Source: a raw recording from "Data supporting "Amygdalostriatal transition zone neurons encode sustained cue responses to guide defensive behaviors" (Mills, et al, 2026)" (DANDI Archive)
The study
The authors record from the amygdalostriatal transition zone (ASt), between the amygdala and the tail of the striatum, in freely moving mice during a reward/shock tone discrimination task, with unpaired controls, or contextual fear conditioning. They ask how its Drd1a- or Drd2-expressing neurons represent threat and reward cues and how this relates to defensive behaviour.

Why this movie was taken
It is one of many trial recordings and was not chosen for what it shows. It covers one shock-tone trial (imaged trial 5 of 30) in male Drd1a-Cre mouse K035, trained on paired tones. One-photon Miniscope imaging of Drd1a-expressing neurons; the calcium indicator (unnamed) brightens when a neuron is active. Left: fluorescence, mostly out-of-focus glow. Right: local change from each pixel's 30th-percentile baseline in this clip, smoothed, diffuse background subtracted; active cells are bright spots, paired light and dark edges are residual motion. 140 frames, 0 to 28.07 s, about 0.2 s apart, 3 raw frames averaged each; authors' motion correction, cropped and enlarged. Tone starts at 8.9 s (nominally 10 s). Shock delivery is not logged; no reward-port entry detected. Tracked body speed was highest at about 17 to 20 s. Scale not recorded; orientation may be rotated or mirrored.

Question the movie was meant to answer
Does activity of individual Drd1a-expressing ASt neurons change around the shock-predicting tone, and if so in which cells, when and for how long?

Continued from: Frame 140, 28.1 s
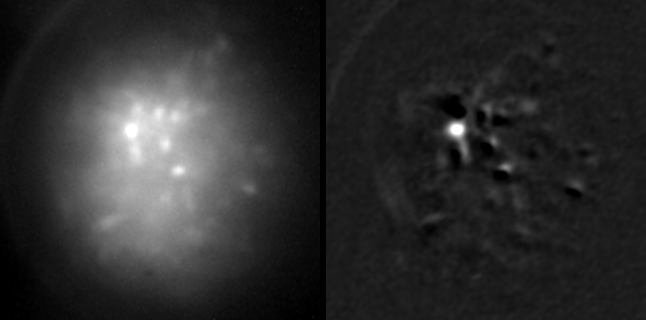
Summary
Drd1a-expressing ASt neurons are probably mostly striatal-type projection neurons, which in striatum rest hyperpolarised and fire when strong excitatory inputs converge. Spiking admits calcium, so the indicator reports bursts with tails that outlast them, here by 1 to 3 s to half-decay for most sharp cells.

Before the tone, many neurons were already active. One burst at about 0.4 to 1.6 s. A central neuron rose from about 3 s, peaked near 6 s and was running down at tone onset (8.9 s). Others fired at about 6 s (a cell farther out), 6.7 s (a deeper source) and 8 s (an outer peripheral cell).

No strong new activity followed onset for almost 4 s, while the mouse stayed nearly still until about 11 s. The central neuron's neighbour then fired (about 13.3 s) as movement resumed, the peripheral cell at 14.3 s, and the first burster again at 17.4 s as fast movement began. At 18.6 to 18.8 s the whole tissue brightened by about 8% and fell back within a second. Three sources then rose together and peaked at 20.5 to 21 s. The far-peripheral (23.4 s) and outer peripheral (25.4 s) cells followed, and the central neighbour burst from 27 s to the end. Brain displacement produced many paired edges from 12.3 s.

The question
Partly. Individual neurons clearly change activity, but no strong response can be tied to tone onset. From 8.9 to 12.5 s pre-tone signals decay smoothly, and only one very weak, broad source (9.3 to 9.9 s) has the shape and timing of an onset response. Later bursts are clear at 13.3 s (half-decay 2.6 s), 14.3 s (1.0 s), 17.4 s (1.4 s), 20.5 s (1.8 s), 21.0 s (2.4 s; faint by 27.5 s), 25.4 s (1.2 s) and from 27 s. These durations include calcium clearance.

The cells active at 13.3, 14.3 and 17.4 s were also active before the tone, and similar transients are common in a tone-free recording of this mouse, so spontaneous firing is plausible. Movement and an unlogged shock are confounded with the later events, and tissue shifts could hide weak responses. Repeated trials are needed.

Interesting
1. The tissue-wide brightening at 18.6 to 18.8 s comes 9.7 s after tone onset, near the tone's nominal end. Two other shock-tone recordings brighten 9.7 to 10.5 s after onset and two unpaired ones show no comparable rise then, so a shock-evoked population response is likely. Confidence is moderate: shock is not logged, the brain was shifting, and the glow fell faster than cellular calcium. Logged shock times and omitted-shock trials would test it.

2. Three sources (cluster-edge, farther out and the elongated patch) rose together between about 19 and 21 s, after this event and as fast movement ended. They could carry an after-shock or movement-offset signal; in dorsal striatum, separate direct-pathway ensembles mark movement onset and offset (PMC12590872). Confidence is low from one episode. Aligning activity to many movement stops, with and without shock, would separate the two.

3. The central neuron's processes stay filled while its soma brightens to about 6 s, then lose calcium faster than the soma. Thin dendrites may clear calcium faster or lose synaptic drive earlier. Confidence is moderate to low, given overlapping cells and a saturated soma. Two-photon imaging of sparsely labelled cells would resolve it.

